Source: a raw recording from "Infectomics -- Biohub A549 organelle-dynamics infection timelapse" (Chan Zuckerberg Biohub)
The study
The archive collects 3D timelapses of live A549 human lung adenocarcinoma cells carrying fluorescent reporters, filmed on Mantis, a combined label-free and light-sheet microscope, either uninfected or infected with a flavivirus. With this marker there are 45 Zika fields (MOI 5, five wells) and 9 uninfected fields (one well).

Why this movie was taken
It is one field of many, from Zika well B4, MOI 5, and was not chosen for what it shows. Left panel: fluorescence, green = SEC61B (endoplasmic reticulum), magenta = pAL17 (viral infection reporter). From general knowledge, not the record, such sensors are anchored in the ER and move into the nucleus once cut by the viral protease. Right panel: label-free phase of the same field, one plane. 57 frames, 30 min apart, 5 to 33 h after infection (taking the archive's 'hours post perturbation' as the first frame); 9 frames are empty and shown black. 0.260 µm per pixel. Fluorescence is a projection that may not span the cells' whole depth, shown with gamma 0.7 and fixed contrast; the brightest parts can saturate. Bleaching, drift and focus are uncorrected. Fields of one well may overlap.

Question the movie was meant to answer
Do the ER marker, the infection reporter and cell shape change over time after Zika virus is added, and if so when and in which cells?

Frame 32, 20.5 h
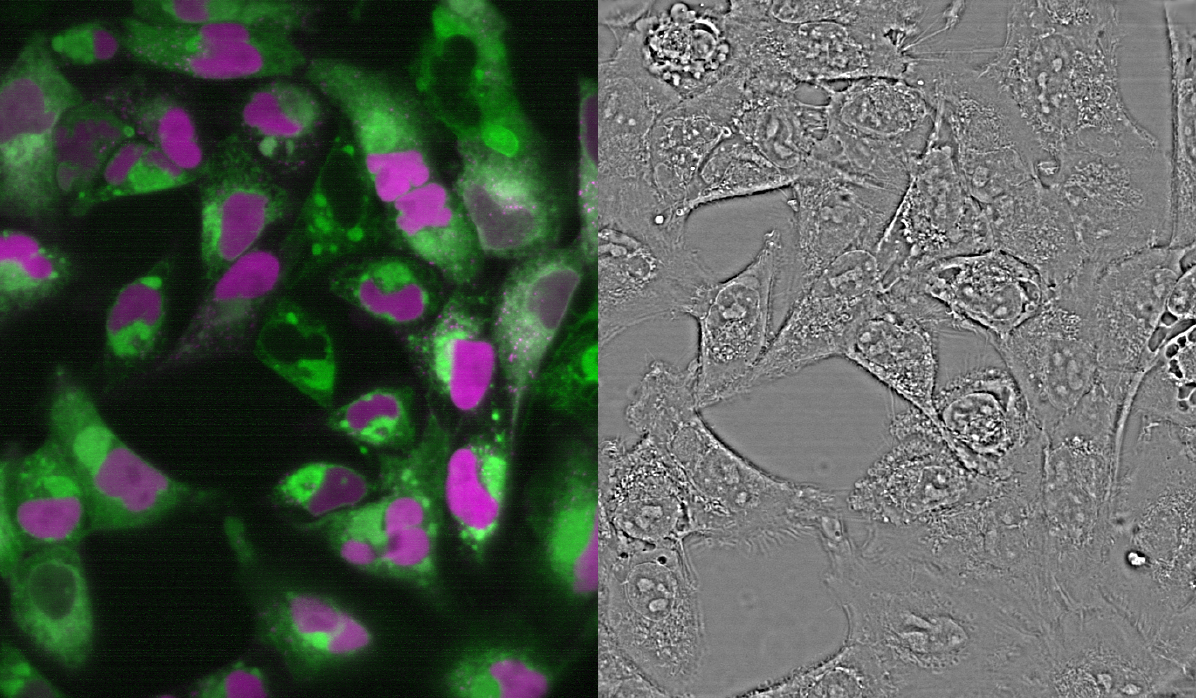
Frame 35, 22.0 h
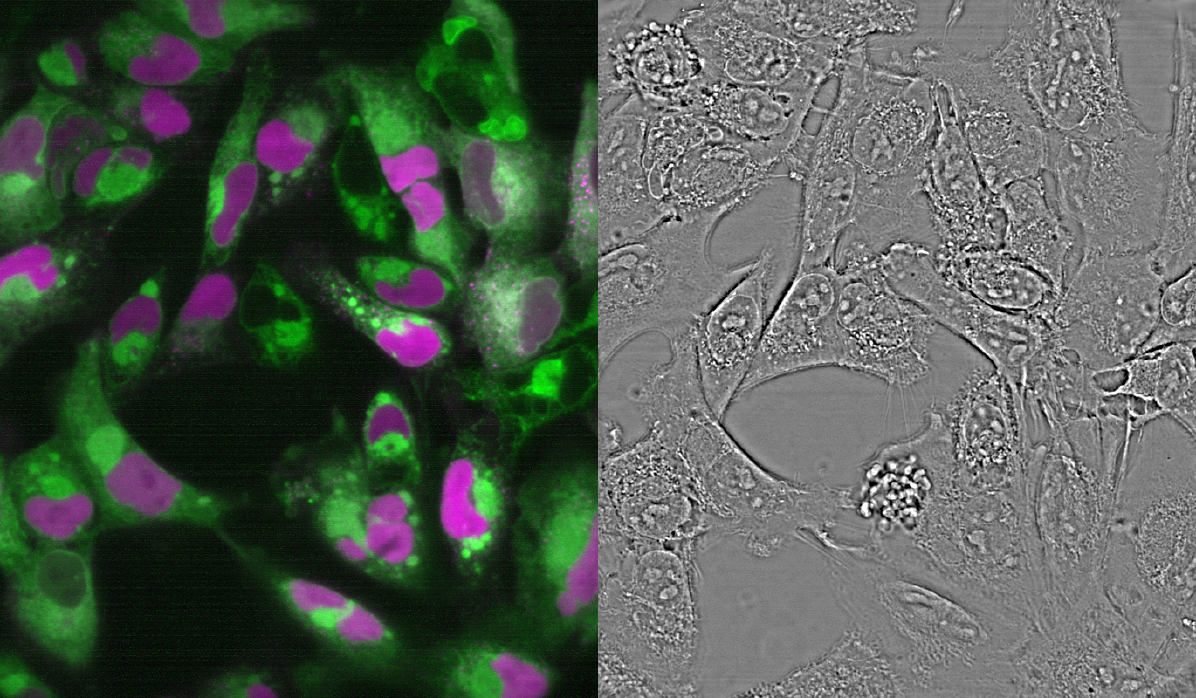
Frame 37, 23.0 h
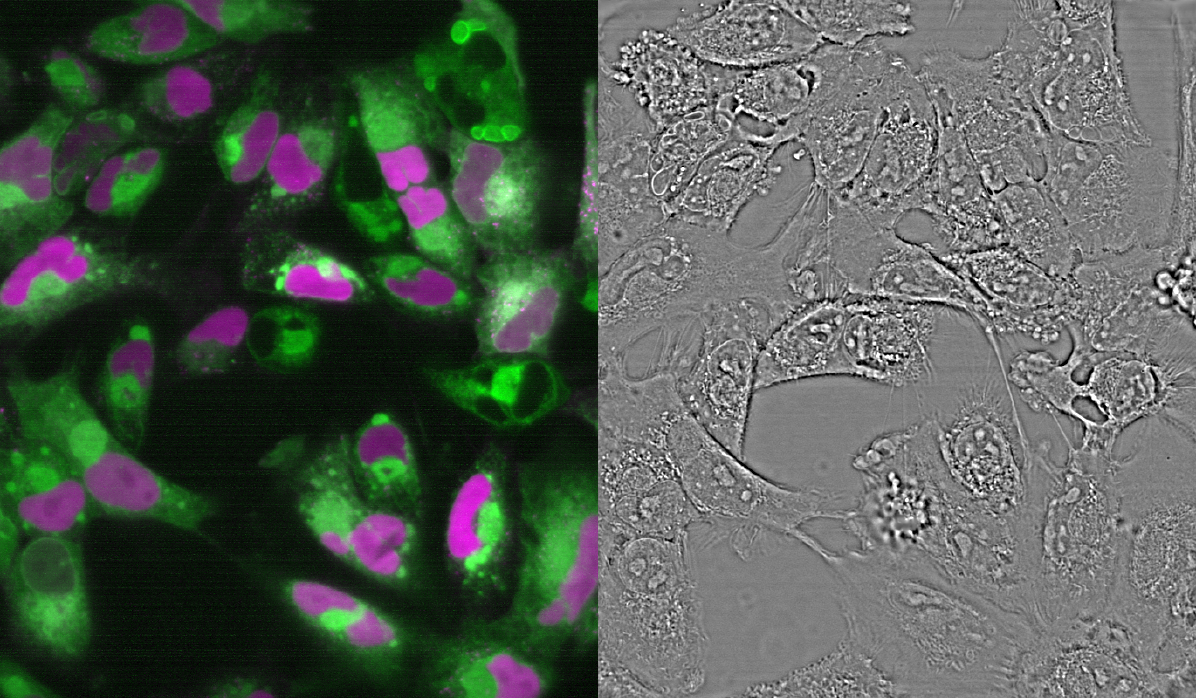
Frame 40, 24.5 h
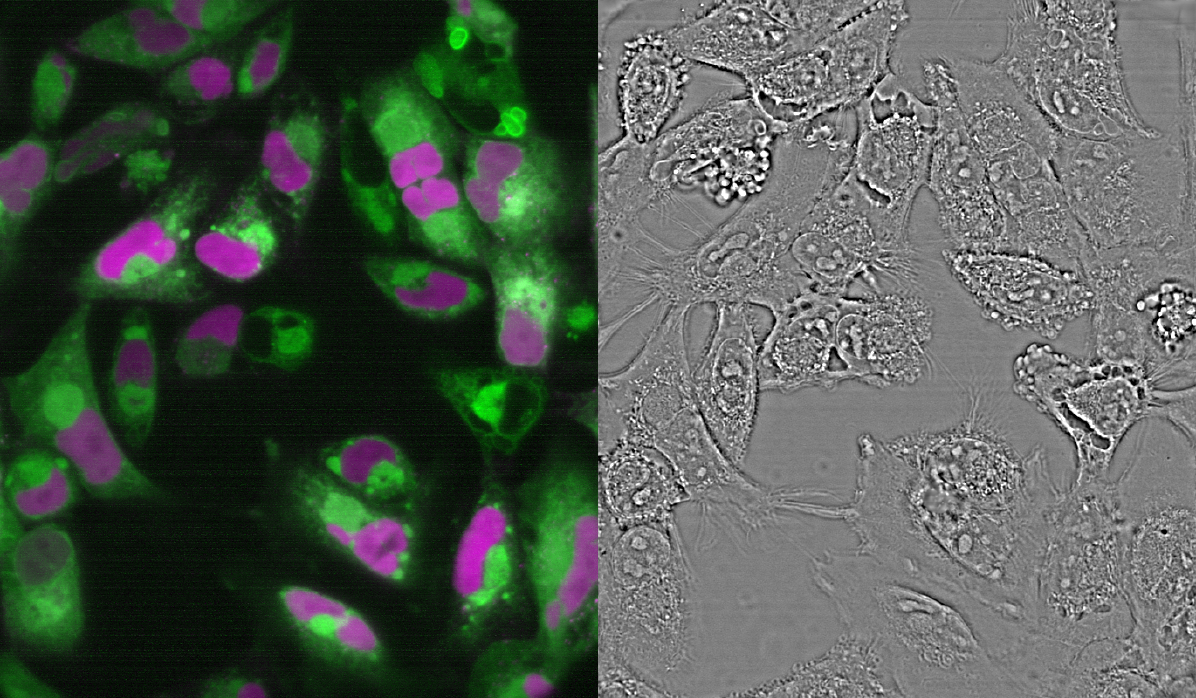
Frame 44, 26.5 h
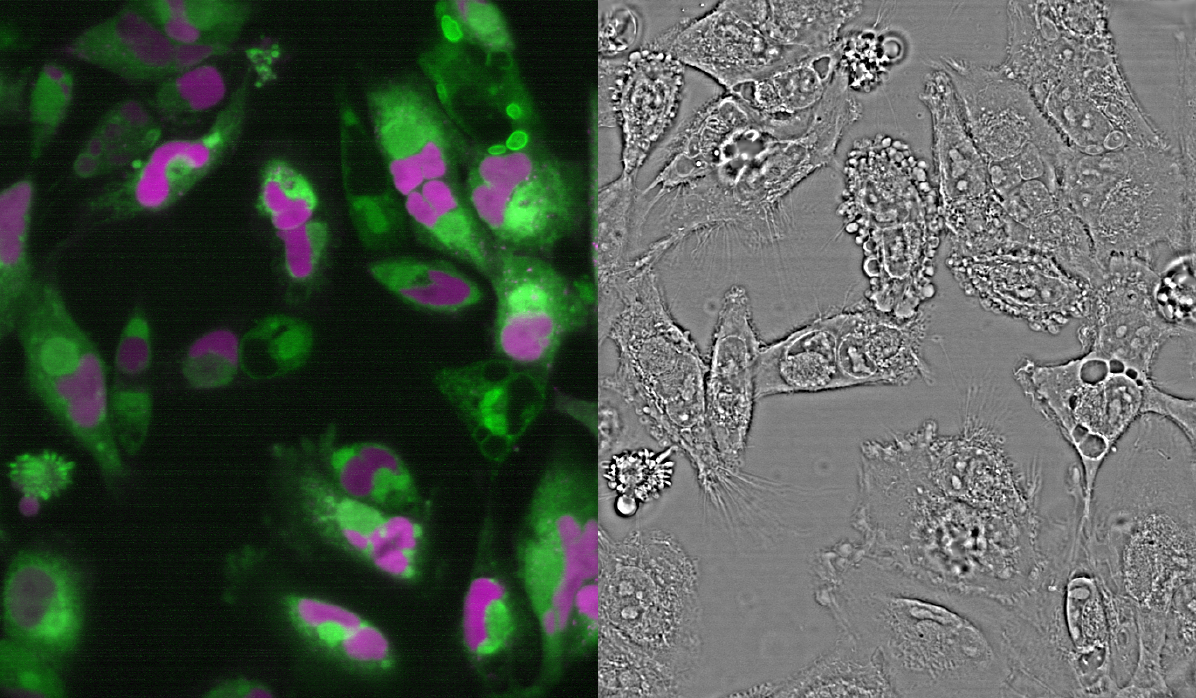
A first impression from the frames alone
In the late lineage, ER gathering may start before pAL17 enters the nucleus. Note 18 puts nuclear gain first and ER compaction second. In this pair a perinuclear haze rich in SEC61B and pAL17 is already visible at 20.5-22.0 h, when the nuclei are still dim. Nuclear pAL17 rises clearly at 23.0-24.5 h while the haze tightens into a bright mass. These cells spread widely and convert late, so they give the cleanest view of the order. Inference: membrane remodelling might precede enough protease to convert the reporter, or reporter import might simply lag cleavage. Thickening of the cells near the nucleus could also produce a haze.

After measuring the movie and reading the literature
ER gathering leads reporter in few cells
In two sister cells infected with Zika virus, internal membrane began to bunch beside the nucleus at most about two hours before the infection sensor visibly entered the nucleus, but of nine other infected cells only two showed that order and seven showed the sensor first, so the lead is not a rule.

The proposal, that ER gathering precedes nuclear entry of the reporter in late-converting cells, does not hold as a rule. In nine other infected cells measured the same way, gathering came first in two and nuclear gain in seven, two of those by a single frame. Proof that membranes change before protease acts would need an independent protease or viral RNA readout and the z-stack; neither is available.

In the pair itself a short lead is visible. The cell divides at 17.5-18 h. In the upper daughter the juxtanuclear SEC61B peak climbs from about 20 h while nuclear pAL17 is flat until 21 h. In the lower daughter gathering begins at 21.5 h, one frame before the nuclear rise. Point estimates are positive in two of two daughters, about 1-1.5 h and 0.5-0.9 h, but the intervals are fragile: dropping the frames before a black-level step brings the upper interval to zero, and the lower contrast estimate includes zero on several windows. By 22 h both nuclei are already 20-30% up.

Ordinary respreading is a weaker rival: three of three uninfected daughters showed flat or fading haze and no nuclear gain. Yet their contrast overlaps the pair's early values, the mother had a haze that dispersed, and the reporter concentrates in the haze alongside SEC61B, so gathering and added thickness cannot be told apart.

The pictures could contribute. They are partial-depth projections with gamma and fixed contrast; thickness could produce a haze, the core clips from about 23 h, the black level steps at frame 30, and 8-10% loss of reporter signal could hide a small early nuclear gain. None of these alone explains the lower cell's rise at frame 34.

The counts also have limits. Cells were chosen by eye, three were clipped, one already had a haze, one was sampled every second frame, and one cell's fitted contrast onset disagreed with the threshold rule. They show that both orders occur, not how often.

What is seen: a short lead in one pair and mixed order elsewhere. What is inferred: the two processes start together within these readouts, and accumulation over background delays the visible nuclear signal. The nearest opened paper, PMC9640912, already shows nuclear reporter gain correlating with perinuclear ER increase in dengue infection, and PMC10754076 shows Zika concentrating ER beside the nucleus. Only the within-cell order was not found in print, and here it is inconsistent, so interest is low.

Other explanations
1. Membrane remodelling truly precedes appreciable protease activity: about 7%. For: upper daughter, B2_b, B2_a1. Against: 7 of 9 other cells show conversion first; late nuclear signal does not show late cleavage. PMC10754076 reports that bortezomib, which it links to disturbed processing of viral proteins, hinders central compartments. The needed test, an independent measure of protease or viral RNA in the same cells, cannot be run here.

2. Post-division re-spreading, ER re-centring or thickness makes the early haze, followed by true compaction: about 15%. For: the upper haze appears 2-2.5 h after division; SEC61B and reporter rise together in the haze in both cells; the mother's earlier haze came and went. Against: three uninfected daughters show flat or falling haze peaks (162 to 124, 159 to 143, 129 to 125), and the haze passes continuously into the tight core. Uninfected contrasts (1.1-2.35, one small cell to 3.3) overlap the pair's 2.0-2.4, so only the trend discriminates. The test by z-stack cannot be run here.

3. Artefact as sole cause: about 3%. The black-level step affects the upper cell's baseline, not the lower cell's rise at frame 34; clipping begins too late.

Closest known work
NEAREST: PMC9640912 (opened: passages in a check, Results and Discussion). FlavER: ER-anchored, protease-released nuclear reporter plus ER marker, dengue, U2OS cells, 20-min live imaging. SAME: per-cell nuclear gain (from about 8 h, half-maximum about 14 h) and rising perinuclear ER signal, positively correlated, absent in mock cells. DIFFERENT: dengue, luminal KDEL marker; the text read does not report which comes first within a cell. Figure 7-8 captions suggest the curves are plotted separately over time; figures not viewed. LEFT AS NEW: only the within-cell order in Zika-infected A549 cells, found here to be mixed.

PMC10754076 (opened, passages). Zika and dengue in HeLa: ER clusters converge into perinuclear main replication compartments, rising with viral RNA from 16 h. SAME: perinuclear ER concentration seen live. DIFFERENT: in the passages read, no translocating protease reporter and no order against protease activity.

PMC7708840 (abstract only): Zika induces a dense tubular matrix in the central ER; no order against a reporter in the abstract.

PMC7600424 (abstract only): enterovirus version of the dual-reporter idea.

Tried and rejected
Automated masks with a top-tenth fraction (close to the first reader's proposed measure) were noisy and depended on the mask: it rose in the upper cell from 0.15 to 0.20 by frame 32, before nuclear gain, but in the lower cell stayed at 0.15-0.19 with no clear rise, which does not support the lead there. Replaced by peak/surround around a hand-placed haze. Half-maximum times rejected: the core saturates and the nuclear signal is still rising. Reporter lost relative to SEC61B in the ER, as an earlier cleavage readout, had onsets too uncertain to use. Broken-stick fits for A3_a and B3_a were too broad to order; A3_c's contrast fit favoured gathering first by 1.0 h [0.5-1.55], against the 20% rule, which puts its nucleus one frame earlier; its peak is clipped. Re-fitting after the black-level step removed the upper cell's clear separation from zero. Cells outside the pair were picked by eye, so counts are not population rates.

